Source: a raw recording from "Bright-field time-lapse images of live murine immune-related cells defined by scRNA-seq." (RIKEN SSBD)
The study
The depositors filmed single live mouse cells in bright field (Nikon Ti2-E inverted microscope, 20x objective), then isolated them with an automated cell picker and profiled them by single-cell RNA sequencing, which gave each cell its type. One set covers three cell lines; the other covers primary peripheral blood mononuclear cells (CD4+ T, CD8+ T and B cells).

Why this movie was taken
It is one of many recordings pairing a cell's live appearance with its sequenced type, and was not chosen for any event. It shows one primary CD8+ T cell. There is no label or reporter: grey level is optical contrast and depends on focus. One focal plane, 30 frames, 1 min apart, 0 to 29 min. The field is 32 x 32 µm, enlarged 4x from 100 x 100 pixels (0.08 µm per pixel as shown), so fine detail is limited; contrast is fixed and no frames were dropped or averaged. The crop appears to be re-centred on the cell in each frame (inferred), so travel across the dish cannot be read. No treatment, stimulus or control is recorded; medium, temperature and substrate are unknown.

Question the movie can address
What do the outline and visible interior of this cell look like over 29 min, and do they change?

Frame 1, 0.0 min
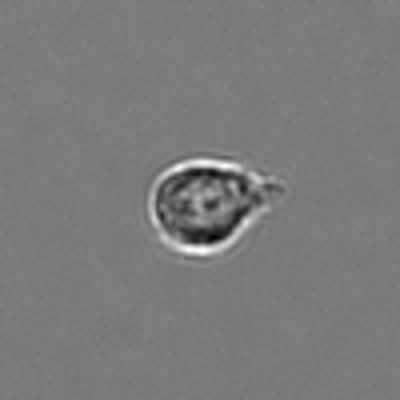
This CD8+ T cell is polarised: a rounded body about 8 µm across tapers at one side into a narrow, lower-contrast projection roughly 2–3 µm long. The size fits a small resting mouse lymphocyte, in which a large nucleus fills most of the cell and leaves only a thin shell of cytoplasm. The mottled interior, with a dark spot near the middle, probably reflects mostly nuclear texture such as chromatin clumps or a nucleolus, but without a label I cannot separate nucleus from organelles.

In other work, T cells hold such shapes through a cortex of actin and myosin II under the membrane. Actin polymerisation pushes a front outward, while myosin contraction rounds the body and gathers a rear stalk, the uropod. Circulating CD8+ cells are often nearly round until chemokine, adhesion or antigen polarises them; none is recorded here.

The projection could therefore be a uropod, a small leading protrusion, a bleb, or a tether to the substrate. A single frame holds no displacement, so it cannot decide. The continuous, smooth outline elsewhere gives no sign of membrane rupture or widespread blebbing. The coming minutes can test whether this asymmetry is stable or is continually remodelled.

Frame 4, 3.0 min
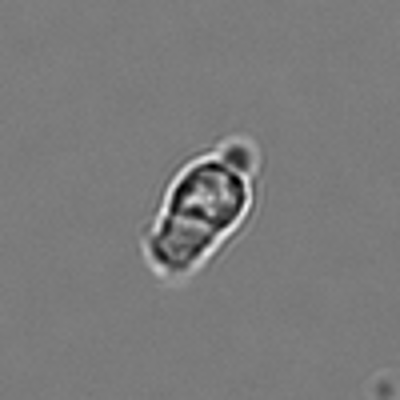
The T cell sets off: almost stationary at first, it builds a front and starts to crawl. Against the fixed background texture its centre shifts only about 1 µm in the first minute, 4 µm in the second and 10 µm in the third. The narrow projection gives way by 1 min to short, irregular protrusions on the same side. By 2 min a thin, ragged sheet has spread about 6 µm on the opposite side, while the compact body still sits within its old footprint. That makes the sheet a newly formed front rather than the old protrusions swung round, probably a lamellipodium driven by Arp2/3-branched actin.

By 3 min the cell has moved past the sheet's former edge, leaving almost none of its old footprint covered. The sheet was therefore probably refilled by the advancing body rather than pulled back. The cell is now a rod about 10 µm long with a blunt, paler lobe leading. A 2 µm knob trails at the other end, where myosin II has probably gathered a uropod, though a bleb or attached particle is possible. The dark band across the cell may be the nuclear edge or a cortical constriction; it is not evidence of division.

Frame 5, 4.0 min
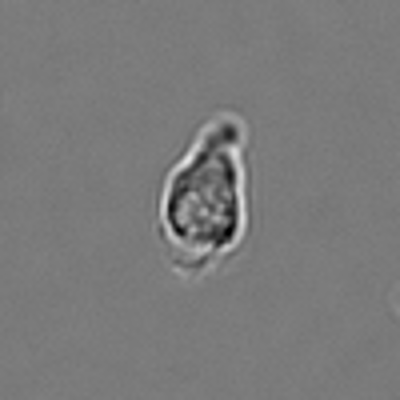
The T cell now looks and moves like a migrating lymphocyte with a thin front and a narrow rear. Its centre advances about 6.5 µm in this minute, away from the knob. The knob seen at 3 min has stayed at the same end and joins the body through a tapering neck, making a stalk about 3 µm long. That continuity and its trailing position favour a uropod over an attached particle, probably gathered by myosin II contraction. At the leading end, the blunt lobe has given way to a faint sheet reaching about 2 µm beyond the body, probably a small actin-driven lamella.

The widest, most mottled part of the cell now lies just behind this sheet, and the dark cross-band is gone. The nucleus and cytoplasm may have flowed into the lobe, making the band a passing constriction or nuclear edge, though rotation or focus could also alter it.

A speck near the field's edge shifts about 7 µm toward the stalk side, by the same amount as the background texture, so it probably lies on the dish while the cell crawls past. In other work, primary T cells on chemokine average about 13–15 µm per minute (PMC2845813), so this pace is plausible for crawling.

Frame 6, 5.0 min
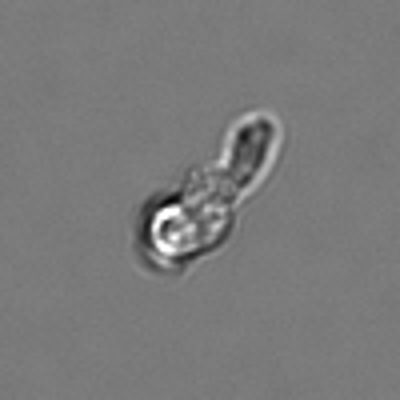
The T cell stretches because its front outruns its rear. Its centre moves about 6 µm away from the old stalk; along that path the leading edge gains about 8 µm and the rear only about 4. It spans about 15 µm, up from about 13 µm including the sheet. Where the narrow stalk had been is now a blunt trailing lobe about 6 µm long and 3 µm wide, joined through a pale, granular middle to a leading rounded end about 7 µm across.

The lobe is therefore an enlarged rear, not a new front. Cytoplasm was probably squeezed or left in it while the front pulled ahead; drag from a lingering adhesion could explain the lag, although the rear did not stay fixed.

The ends probably also sit at different heights. Contrast reverses between lobe and rounded end, so the sharp rim and bright spots there are mainly a focus effect, not new organelles. The granular waist is probably where the cell crosses the focal plane, perhaps with a ruffle at its edge. Both parts are continuous, favouring one reshaped cell over division or a second cell.

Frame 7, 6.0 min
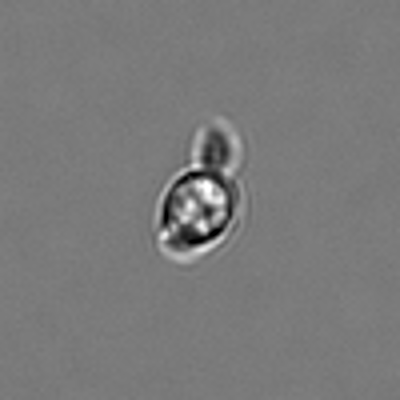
The T cell hauls in its rear while it keeps crawling. Its centre moves about 8.5 µm, far enough to clear its previous footprint, and its path turns by about 55°. It shortens from about 15 to 11 µm, and the granular waist is gone, leaving a rounded body about 6 µm across with a pinched junction to the trailing lobe. The lobe has shrunk from about 6 to 3.5 µm and swung by roughly 20° relative to the body.

Probably, myosin II contraction drew the lobe in and returned its cytoplasm to the body. Its shrinkage at the trailing end suits a retracting uropod. Because the lobe is blurred, part of it may instead be tilted or hidden against the body.

The coarse mottling now fills the rounded body, where the nucleus probably sits, while the lobe looks more uniform. In other migrating T cells the nucleus lies ahead of an organelle-rich uropod, and that order holds here. On the side away from the lobe, a smooth 1–2 µm pocket with one bright spot could be a small new leading protrusion.

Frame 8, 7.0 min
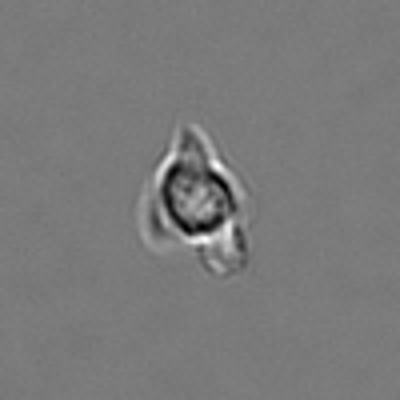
The T cell splits its front into rival protrusions while its rear stays fixed in place on the cell. It has moved about 9 µm, directly away from the old lobe. Around a compact body still about 6 µm across, a granular, flap-like protrusion about 3.5 µm long has appeared on the leading side, and a faint flap reaches 1–2 µm from the neighbouring flank. Both are probably actin-driven lamellae or ruffles; the flank flap may have grown from the pocket seen at 6 min. Blebs remain possible, and one-minute sampling hides the order in which the flaps formed.

The trailing lobe has lost its pinched junction and narrowed to a pointed cone about 3.5 µm long. It has advanced about as far as the body, so it is not firmly anchored; a rear drawn in by myosin II would fit.

In other migrating T cells, competing protrusions often precede a turn as one wins and the others retract.

The weaker mottling inside is probably a focus change, not altered chromatin.

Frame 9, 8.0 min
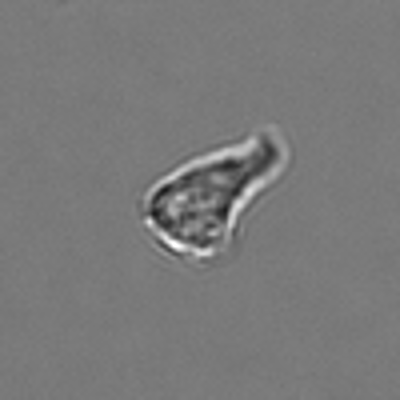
The T cell turns, and the flank protrusion wins. Its path swings by about 50° toward the side where the faint flank flap lay, and its centre moves about 10 µm that way in one minute. Both flaps seen at 7 min are gone, and the cell is now a smooth wedge about 13 µm long: a broad leading end about 7 µm across tapers without a pinch into a trailing stalk roughly 3 µm wide.

The stalk points about 60° away from the old cone, so the rear has swung in behind the new direction. The leading edge gained over 11 µm along this path and the rear about 7, which accounts for the stretch. Probably the granular flap was withdrawn or absorbed, while myosin II narrowed the stalk. No thin lamella extends from the broad end at this instant, although that end leads.

The mottling again fills the broad end, probably around the nucleus, and the heavy dark rim has thinned. The body may have flattened against the substrate, though a focus change would do likewise.

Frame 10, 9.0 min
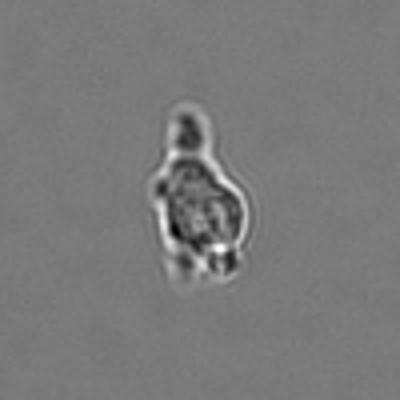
The T cell turns back by about 50° and its broad, leading end becomes active again. It crawls nearly 9 µm with the stalk trailing. Two short protrusions, each about 2–2.5 µm long, now extend from the leading end, roughly opposite the stalk, so the single axis at 8 min did not mean protrusion had settled. Actin polymerisation probably drives both, although their rounded outlines also allow pressure-driven blebs. They differ in sharpness, so they probably lie at different heights. A knob about 1 µm across on one flank could be another small bleb or ruffle, or an attached particle.

The stalk now points about 60° from its 8 min direction and again meets the body at a distinct neck. Myosin II probably narrows the neck, keeping the mottled, probably nucleus-filled body out of the stalk. The path and the stalk swing by similar amounts, so the rear has followed the front round rather than the cell pivoting on the spot. The intact rim and similar overall length give no sign of cell collapse.

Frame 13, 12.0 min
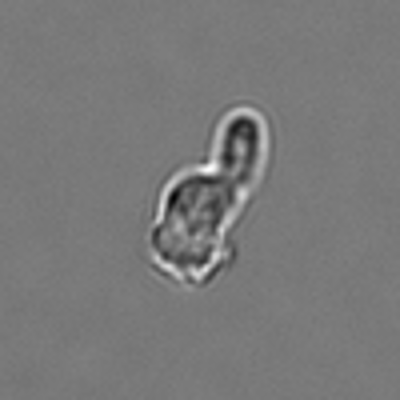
The T cell crawls steadily, covering about 21 µm in three minutes on a nearly straight path while remodelling both ends. The rear stalk lengthens from about 3–4 to 6–7 µm by 10 min and is still about 6 µm long now, while total length stays near 15 µm. The stalk's tip moves forward by 6–8 µm each minute, much as the front does, so the rear is not anchored. Cytoplasm has therefore probably been redistributed within a moving cell, squeezed into the stalk by myosin II contraction.

The leading end cycles: its two protrusions are replaced by a blunt cap by 10 min, the edge is smooth by 11 min, and it is now angular, with a small side knob. This suits bursts of actin-driven protrusion, though small blebs remain possible. The smooth edge at 11 min did not stop the cell. The earlier flank knob disappeared by 10 min, so it was more likely a bleb or ruffle than a fixed particle.

Between 11 and 12 min, the neck sharpened and the stalk swung roughly 40° relative to the body's old axis, while the path turned only about 20°; the stalk mostly bent.

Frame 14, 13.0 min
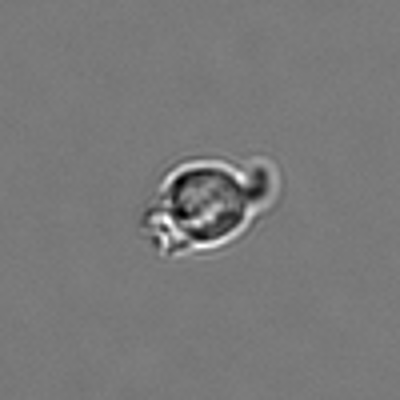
The T cell slows and makes a sharp turn as it withdraws much of its rear stalk. It moves less than 5 µm, its slowest minute since it set off, and its path swings by about 70°. The stalk shortens from about 6 to 3 µm, thins and curls into a hook, and the whole cell shortens from about 15 to 12 µm. Myosin II probably pulled the rear in, returning cytoplasm to the body, which is now rounder and about 6–7 µm across. The stalk's fainter halo suggests it may also have lifted from the focal plane, so foreshortening could account for some of the loss.

The angular cap has become a folded fringe on the leading side, reaching about 2.5 µm beyond the body, more like actin-driven ruffles than smooth blebs. The front-to-rear axis has turned by roughly 40°, less than the path, so front and rear have not simply rotated as a rigid unit. The rear still trails, and polarity survives the contraction. The bright band inside could be a nuclear fold or edge, or organelles, but focus alone could produce it.

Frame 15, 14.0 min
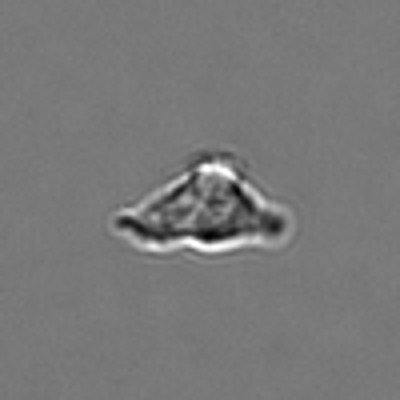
The T cell makes a sudden dash: it moves about 16 µm in one minute, more than its own length, continuing almost straight on from its last heading. It has stretched from about 12 to 13–14 µm and become three-cornered. The folded fringe gives way to a pointed extension at the leading corner, while the hooked stalk becomes a blunt trailing knob about 2 µm across. The knob is probably the old rear, uncurled, so front-to-rear polarity persists despite the odd shape.

The dash could follow release of the rear, letting a contracted cell spring forward, but adhesion is not visible. A brief slide with loosened contact also remains possible.

A third corner has formed on the flank between the two ends, capped by a thin fringe about 3.5 µm wide that may be a new actin-driven ruffle. If so, the cell may be starting to turn. Alternatively, cortical tension may be drawing the edges straight between the corners.

The mottling now fills the triangle, so the nucleus has probably been deformed with the body, though the pale internal lines could come from focus.

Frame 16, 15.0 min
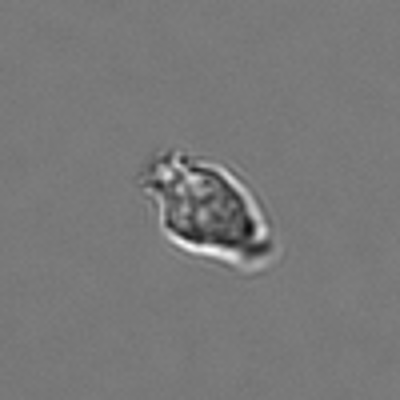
The T cell slows and turns toward its new flank protrusion. It moves about 6 µm after its dash, and its path swings by about 55° to the side where the flank fringe had formed. The cell shortens from about 14 to 12 µm and becomes a compact body about 7 µm across. The pointed extension and flank fringe are gone, replaced by a ragged crown about 3–4 µm wide, lying between their former positions and facing the new direction. Its short, separate projections look more like actin-driven ruffles or small spikes than smooth blebs.

Opposite the crown, the knob persists as a trailing stub under 2 µm long, which supports its identity as the rear. Myosin II probably withdrew the pointed corner and rounded the body. The long axis has turned by roughly 35°, less than the path, as expected if the flank protrusion helped steer a new front and the rear is still following.

The coarse mottling remains in the rounded body, consistent with a nucleus that reshapes with it. Bright spots near the crown could be membrane folds or organelles.

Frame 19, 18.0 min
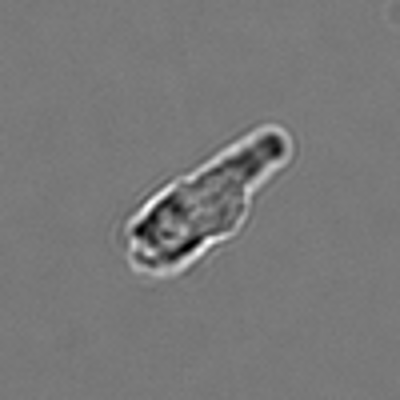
The T cell crawls fast, then turns through a sequence in which its front moves first and its rear follows. By 16 min the ragged crown has filled out into a flap about 3 µm deep, probably an actin-driven lamella, and the rear stub has become a necked stalk about 4 µm long. The cell covers about 12 and 13 µm in the first two minutes on a straight path. By 17 min the flap is gone and a small ruffling fringe lies roughly 60° around the body, while the stalk has barely moved. In the next minute the path turns by 60° toward that fringe, the cell advances nearly 9 µm, the stalk swings about 50° into line and the cell stretches from about 12 to 15 µm. The fringe therefore preceded the turn, favouring steering over a rigid pivot.

Myosin II probably squeezes the rear while the front pulls ahead. Specks on the dish shift together with the background texture as the cell passes, which confirms front-first crawling. By 18 min the front has reached a pair of these specks, so some dark detail at its rim may be debris. The mottled body narrows as the cell stretches, so the nucleus has probably elongated too.

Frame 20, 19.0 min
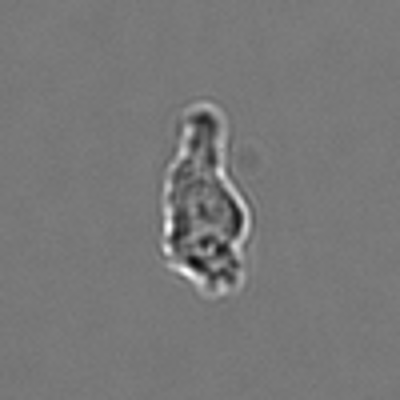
The T cell keeps crawling with its rear stalk trailing and puts out a new, uneven front. It moves nearly 10 µm and its path bends by about 30°. The smooth, blunt end becomes a ragged leading protrusion about 3 µm long and 4 µm wide, set toward one corner, probably actin-driven ruffles or folded lamella. Its several small dark spots could be membrane folds or organelles.

The cell stays about 15 µm long and its stalk 4–5 µm, so this is redistribution with little net contraction. The whole axis swings by roughly 50°, more than the path, while front and rear both advance by about 10 µm; the cell turns while travelling rather than pivoting in place. The body widens slightly to 6–7 µm, and a mottled oval with a dark central spot lies behind the ruffles, probably the nucleus, perhaps with a nucleolus.

A faint blurred speck now lies beside the stalk. It is one of the pair that lay ahead of the cell at 17 min, not the speck at the field's edge at 18 min; it has kept its place on the dish, and the cell has passed it.

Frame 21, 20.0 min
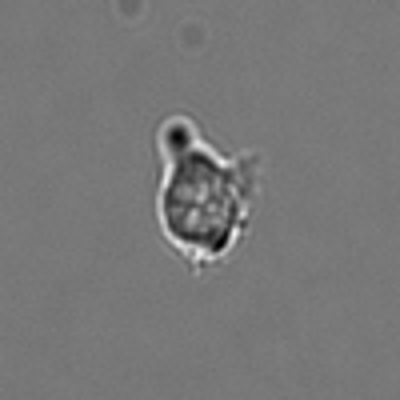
The T cell steers toward the corner where its uneven front stood at 19 min: its path turns by about 50° that way as it crawls nearly 10 µm. It pulls in along its length, from about 15 to 12 µm, as the body rounds to roughly 7 by 8 µm, because the rear advances further than the front. The broad stalk has become a necked knob extending only 2–3 µm, probably drawn in by myosin II. Its dark centre and strong halo suggest a rounded tip lifted above the substrate, as uropods often are in other migrating T cells.

The ragged front has shrunk to a short spike, while a faint, thin sheet now reaches about 2 µm from the flank, roughly 100° around the body. It is probably a second actin-driven lamella, but it lies well off the direction of travel and may yet fail as a front. The rear has shifted by only about 15–20°, less than the path has turned, so the cell has not simply pivoted.

The mottling is coarser and brighter; the rounded, thicker nuclear region or a focus shift could explain this.

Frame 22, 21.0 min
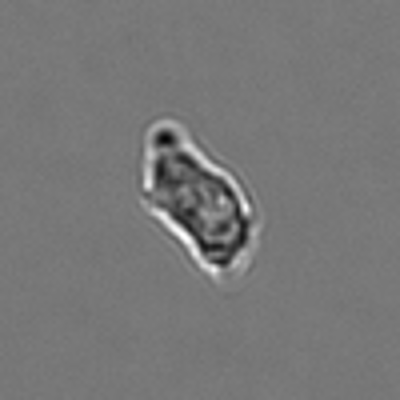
The T cell surges about 13 µm on an almost unchanged course, so the flank sheet flagged at 20 min did not steer it. The cell lengthens from about 12 to 14 µm and narrows from 7–8 to 5–6 µm. The flank sheet and the spike have both gone, and a thin fringe 1–1.5 µm deep now lies at the leading end, between their former positions, probably a small actin-driven lamella. The path bends by less than 5°; the long axis turns about 15°, mostly bringing the cell into line with its course.

The rear knob keeps its dark, rounded tip and trails directly behind, supporting a persistent uropod, but its neck has broadened on one side. A small corner with a broken rim has appeared there, perhaps a local attachment pulling the cortex straight or a weak new protrusion.

The mottling now follows the elongated body, so the nucleus has probably stretched with it. Dark bands just behind the fringe could be membrane folds or a nuclear edge, though a focus shift could contribute.

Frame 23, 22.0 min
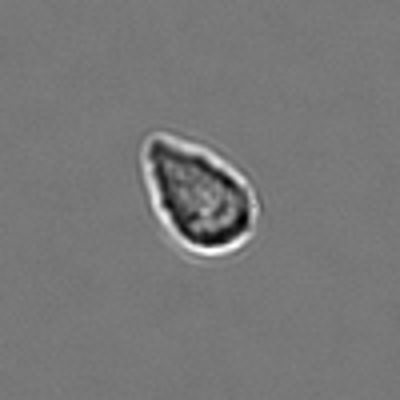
The T cell slows sharply and pauses its large protrusions, but keeps its polarity and course. It moves only about 4.6 µm, against 13 µm in the minute before. The leading end still gains about 3 µm while the rear gains nearly 6, so the cell shortens from about 14 to 11.5–12 µm because the rear catches up. It widens from 5–6 to about 7 µm, becoming a smooth teardrop, probably as myosin II contraction drives cytoplasm into the broad end. The front fringe has gone, leaving only a bump well under 1 µm, too small to call a new front.

The rear knob and its neck have merged into a cone pointing within about 10° of the old axis. The rear pole therefore outlasts the knob, which is better read as a passing shape of the uropod. Its dark tip has vanished too, so it may have settled into the focal plane or been absorbed. The side corner also disappears, so any attachment there was brief.

The mottling follows the wider body, probably with the nucleus rounding inside it. The more even rim suggests less tilt, although a focus shift could contribute.

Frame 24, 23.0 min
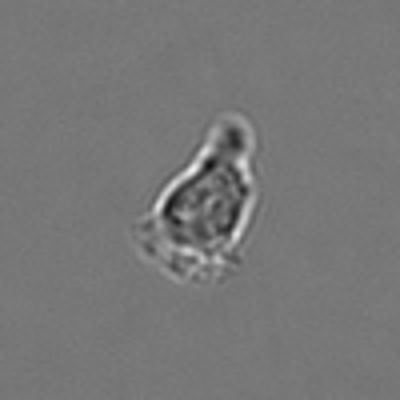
The T cell ends its brief slowdown by spreading its broadest front since 2 min, turning and speeding up. Its path swings by about 50°, toward the fringe, and it moves about 8 µm. The thin, ragged fringe, about 9 µm wide and 2–3 µm deep, skirts the broad leading end; its dark patches and bright folds suggest an actin-driven lamella that is ruffling, rather than smooth blebs. The small bump seen at 22 min lay roughly 90° from the fringe's centre, so it did not grow into this front.

At the other end, the cone has become a necked knob about 3 µm long, with the dark centre and soft halo seen at 20–21 min. Myosin II probably squeezes the neck and lifts the tip again. This return supports a uropod that repeatedly forms and relaxes at a lasting rear pole.

The cell lengthens from about 12 to 14 µm as its front gains about 10 µm and its rear about 5. Its axis swings by roughly 55°, like the path, so it has turned while travelling, not pivoted in place. The mottling stays behind the fringe, where the nucleus probably sits, leaving the front mostly thin cytoplasm.

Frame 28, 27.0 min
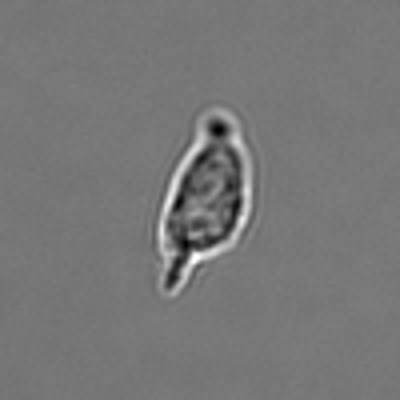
The T cell migrates about 52 µm in four minutes, its fastest stretch, always with the same rear pole trailing. It moves about 12 µm as the ragged fringe becomes a smoother, thicker base about 9 µm wide by 24 min, with mottled cytoplasm in one corner. It has left its 23 min footprint, so this base is a renewed front. By 25 min the cell has moved nearly 9 µm more but shortened from about 14 to 11 µm, with a kinked stalk, as its rear caught up, probably through myosin II contraction.

Then it speeds up to about 14 µm in the next minute, stretching to about 15 µm, with a stalk over 4 µm long and a small leading flap, probably actin-driven. By 27 min it has run another 17–18 µm. The stalk has shrunk to a dark-tipped knob about 2 µm long, and a spike about 3.5 µm long stands near the flap's former position. The spike points forward, so it is probably a folded or narrowed lamella, not a tether left behind, and polarity has not reversed. A broad front is evidently not needed at every moment of fast crawling.

The bright patch near the neck is transient, so probably a fold or lensing by the rounded body.

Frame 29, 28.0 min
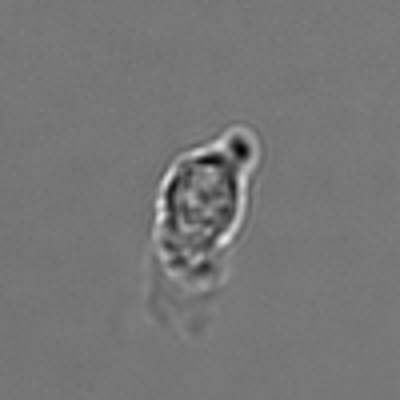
The T cell opens a broad, thin front where the spike stood and crawls about 13 µm with that end leading. The spike is gone, and a faint sheet about 6 µm wide reaches roughly 4 µm beyond the body, probably a lamella driven by branched actin. Its very low contrast suggests that it is thin; its soft edges could also place it slightly out of the focal plane. Because the sheet lies ahead of the moving body, it is not membrane trailing from an old attachment. The spike may have been a folded or early form of such a protrusion, but the cell has moved on nearly a full length, so their continuity cannot be shown.

The opposite pole keeps its dark-tipped knob, shifted about 20° to one side and pointing directly back along the path, which again supports a persistent uropod squeezed and probably lifted by myosin II. The mottled oval, probably the nucleus, stays in the thicker body. Near the front the rim is broken and dark patches gather at the base of the sheet, perhaps folds or organelles where the body thins into the lamella.

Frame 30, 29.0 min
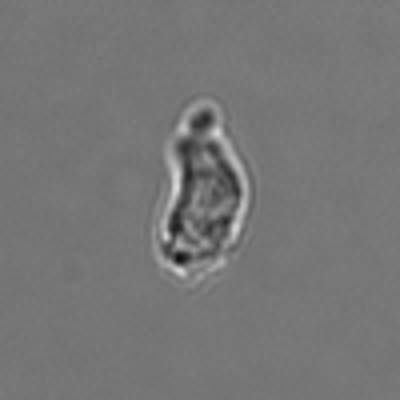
The T cell advances over its broad sheet and draws out into a bent, narrower body, ending the recording still polarised and crawling. It moves about 10 µm in this minute, and its leading edge now lies several micrometres beyond where the sheet ended, so the sheet was probably filled by the oncoming body rather than pulled back. The front is angular with a thin, broken rim, while the body narrows from about 7 to 6 µm. Its length without the sheet changes little, about 14 µm.

The path bends by about 35° and the rear knob swings about as far into line behind it, while the body axis barely turns, so the rear moves independently of a rigid pivot. Its broader neck and softer tip fit a relaxing uropod, though focus may contribute. One flank is concave and the mottling stretches with the body, so the nucleus has probably deformed too. The dark front spot could be a fold or an organelle.

Over 29 min the cell has travelled about 270 µm, ending about 200 µm from its start. Fronts form and vanish within minutes, whereas one rear pole has trailed since about 3 min. The movie shows active migration, but not its trigger.

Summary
This CD8+ T cell is alive and crawling. Although the crop follows it, the background texture and specks on the dish shift as it moves, giving a path of about 270 µm and a net displacement of about 200 µm in 29 min. Probably, branched actin pushes out thin fronts while myosin II squeezes and retracts the rear; neither protein is labelled. The cell is almost stationary as an 8 µm teardrop (0–1 min), spreads a 6 µm ragged sheet on the opposite side (2 min) and sets off past it by 3 min. From then on it moves 5–17 µm per minute, averaging nearly 10, with one stalk, lobe or knob always trailing, best read as a uropod. Fronts come and go within minutes: rival protrusions at 7 min resolve into a turn at 8 min; broad sheets appear at 23 and 28 min. It slows to under 5 µm per minute at 13 and 22 min and dashes 16–17 µm in the minutes ending at 14 and 27 min. Turns of about 50–70° recur, and several follow a new flank or corner protrusion (8, 15, 18, 20 min), suggesting steering from the front. The mottled interior, probably mostly nucleus, deforms with the body. Division, rupture and sustained rounding are not seen.

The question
Partly answered. The outline is answered clearly: it changes in nearly every interval, from teardrop (0 min) to three protrusions around a round body (7 min), triangle (14 min), elongated body with knob (21 min) and bent, polarised body (29 min). Length ranges from roughly 10 to 15 µm. These are the shape cycles of a migrating cell, stretching when the front outruns the rear and shortening when the rear catches up. The interior is answered only weakly. Coarse mottling persists and follows the body's shape (14, 21, 29 min), but bright bands and dark spots come and go with folding, tilt or focus, so no lasting internal change can be established. Nucleus and organelles cannot be separated. In the same dataset two other CD8+ cells crawl at about 8 and 11–12 µm per minute, while a mostly round B cell shifts only about 1.5, so crawling is not peculiar to this cell; but so few cells cannot show what is typical, and nothing here shows what drives it.

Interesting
1. The rear outlasts the front. From about 3 min the cell always leaves the same pole behind, within about 40° of its path, while fronts turn over. A stable uropod may hold the cell's polarity, as in T cells that turn frequently when microtubule loss prevents a stable uropod (PMC2808253). Fairly sure of the trailing pole, though one-minute gaps could hide a brief swap; unsure of its role. Image faster with F-actin and myosin II reporters and a uropod marker such as CD44 or phosphorylated ERM; test with a ROCK inhibitor.

2. The rear knob repeatedly gains a dark centre and soft halo (14, 20–21, 23, 27–28 min). It may be lifting from the substrate as myosin squeezes it; a lensing effect of a rounded tip is equally possible. Low confidence. Z-stacks with a membrane dye, or interference reflection for contact, would decide.

3. The cell migrates vigorously with no recorded stimulus, near the 13–15 µm per minute of activated mouse T cells responding to chemokine (PMC2845813). It could be responding to substrate, serum or handling, or be previously activated. Sure of the movement, unsure of the cause. Compare naive and memory CD8+ cells on inert and ICAM-1-coated surfaces, with and without chemokine, and check this cell's transcriptome for activation genes.

